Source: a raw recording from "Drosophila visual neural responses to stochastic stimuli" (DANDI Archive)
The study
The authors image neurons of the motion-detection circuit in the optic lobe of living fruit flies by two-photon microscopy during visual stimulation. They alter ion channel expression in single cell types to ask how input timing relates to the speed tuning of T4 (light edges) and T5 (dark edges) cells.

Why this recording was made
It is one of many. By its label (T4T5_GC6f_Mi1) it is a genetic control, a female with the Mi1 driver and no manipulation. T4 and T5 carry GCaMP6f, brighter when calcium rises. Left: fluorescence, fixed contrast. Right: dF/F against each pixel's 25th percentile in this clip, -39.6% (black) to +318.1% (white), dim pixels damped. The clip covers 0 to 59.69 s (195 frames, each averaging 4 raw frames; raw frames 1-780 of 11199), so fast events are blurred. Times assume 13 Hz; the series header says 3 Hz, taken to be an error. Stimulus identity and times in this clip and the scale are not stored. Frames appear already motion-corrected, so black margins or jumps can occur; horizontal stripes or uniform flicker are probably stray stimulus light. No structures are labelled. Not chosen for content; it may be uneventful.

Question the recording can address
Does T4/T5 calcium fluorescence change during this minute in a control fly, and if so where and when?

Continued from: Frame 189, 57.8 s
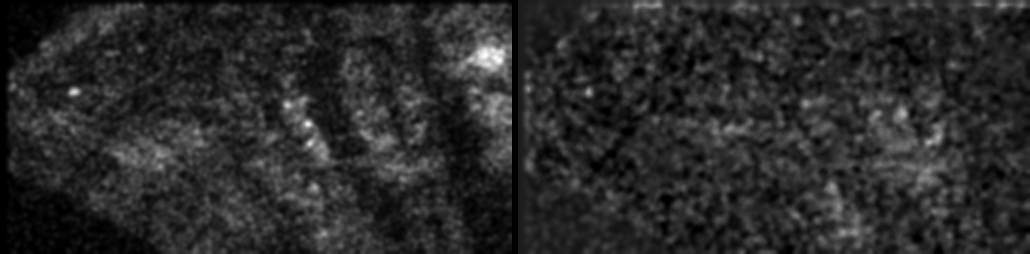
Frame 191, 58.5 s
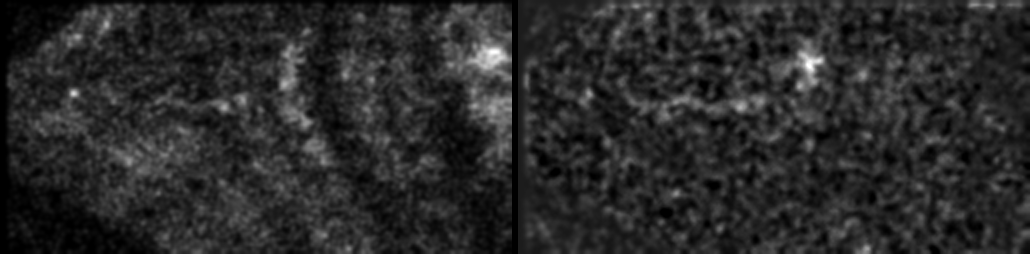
T4/T5 calcium completes its climb and reaches the upper end of the near-side band. The low patches of 57.5 s give way to signal at middle height on both sides at 58.2 s, aligned in a row, and by 58.5 s a compact, branched patch at the band's upper end stands well above baseline while the lower band has returned to rest. The activity thus moves from the lower to the upper part of the band in about one second, much as in the first episode. A bright edge crossing the retinotopic map would recruit terminals in this order, and the light outside the tissue is still climbing.

The strands across the gap fade by 58.5 s, again before the near-side band does, so the two sides repeat their earlier difference.

A long neurite lights up at 58.2-58.5 s at the height the activity has reached, close to the course of the one at 9.8-10.2 s though slightly more winding, so it could be the same fibre or a neighbour. The faint fibre there at rest, the visible small spot and the unchanged cell body all argue against a large shift, which favours calcium in an axon or cell-body fibre serving the active columns.

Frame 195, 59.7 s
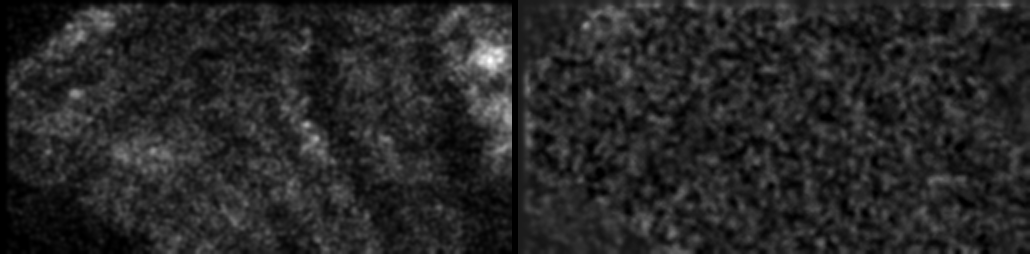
The last active T4/T5 terminals clear their calcium, and the clip ends with the neuropil near rest. The branched patch at the near-side band's upper end holds at 58.8 s, leaves only a weaker remnant slightly higher up at 59.1 s and is at baseline by 59.4 s. Loss of input followed by calcium clearance and GCaMP6f decay would fit this fall, and the last upward step continues the sweep. The band's lower part stays visible but flat in dF/F.

The long neurite is almost gone by 58.8 s, before the patch, so its calcium signal was shorter. The upper margin rises from 58.8 s and is still raised at the end, late and during brightening, as after the first episode, though more weakly.

Over the minute, this control fly shows five main episodes about 12 s apart on average, plus a small late patch after the second. Each coincides with a slow rise or fall of the light outside the tissue, and the terminals rest whenever that light is steady. Moving visual edges are therefore the likeliest cause, although the stimulus itself is not recorded.

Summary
T4 and T5 neurons compute the direction of moving light and dark edges and send axons to four lobula plate layers, where position maps visual space (PMC5582866). GCaMP6f shows where their calcium rises. In this fly, calcium stayed near rest for most of the minute (0.0, 15.7, 38.5, 59.7 s), interrupted by five local episodes. Each coincided with a slow change in light outside the tissue, probably spill from the stimulus screen: rising at about 9-14, 33-37 and from 57 s, falling at about 21-26 and 45-50 s.

From 8.9 s activity swept up the near-side band and both strands across the gap, reaching the top at 10.5 s. At 21.8-23.1 s only the inner strand responded, also upward; a small patch atop the outer strand followed at 25.5-27.1 s. From 32.9 to 37.5 s near-side terminals led, the outer strand followed at 36.0 s, and late activity moved downward. At 47.7-50.2 s a neurite and the lower margin led a cluster in the outer strand. From 56.6 to 59.1 s a weaker upward sweep resembled the first. Edges crossing the retinotopic map probably explain this.

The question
Yes. T4/T5 fluorescence changes: terminal-like patches rise up to about threefold above rest and return to it. The clearest evidence is 9.2-10.8, 21.8-22.8, 34.5-37.2 (including 35.7 s) and 48.6-49.2 s; 57.5-58.8 s is weaker but follows the same order as the first. Frames at 15.7 and 38.5 s are quiet although the outside light is high, so the cells follow the change and not the brightness. The probable cell body rises by only about a quarter near 36-37 s and little otherwise, so general brightening is excluded. Two other control flies with the Mi1 driver show the same rises and falls of outside light at nearly the same times, with calcium episodes during them, which supports a shared stimulus sequence. The movie cannot say what the stimulus was, whether T4 or T5 responded, which layers these are, or anything about speed tuning.

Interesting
1. Brightening and darkening engaged different tissue: the far upper margin rose only during brightening (10.5-11.7, 34.8-36.0, from 58.8 s), the far lower margin only during darkening (22.5-23.1, 47.7-49.2 s). These could be T4 dendrites in the medulla and T5 dendrites in the lobula. Confident of the pattern, unsure of identity. Test with T4-only and T5-only drivers.

2. Direction of spread and choice of strand varied together: upward in all three bands (9.2-10.5, 57.5-58.8 s), upward in the inner strand alone (21.8-22.8 s), downward late in the third episode, mainly in the outer strand (36.0-37.2 s). Layers with different preferred directions would do this. Moderately sure. Test with edges of known direction and labelled layers.

3. Long neurites lit up with the terminals, the same one at 9.8 and 35.1-36.3 s, a close neighbour or the same fibre at 58.2-58.5 s, and a different one at 47.7 s. They are faintly visible at rest, so calcium in axons or cell-body fibres is likelier than refocusing. Test with fast volumetric imaging and a calcium-insensitive second fluorophore.

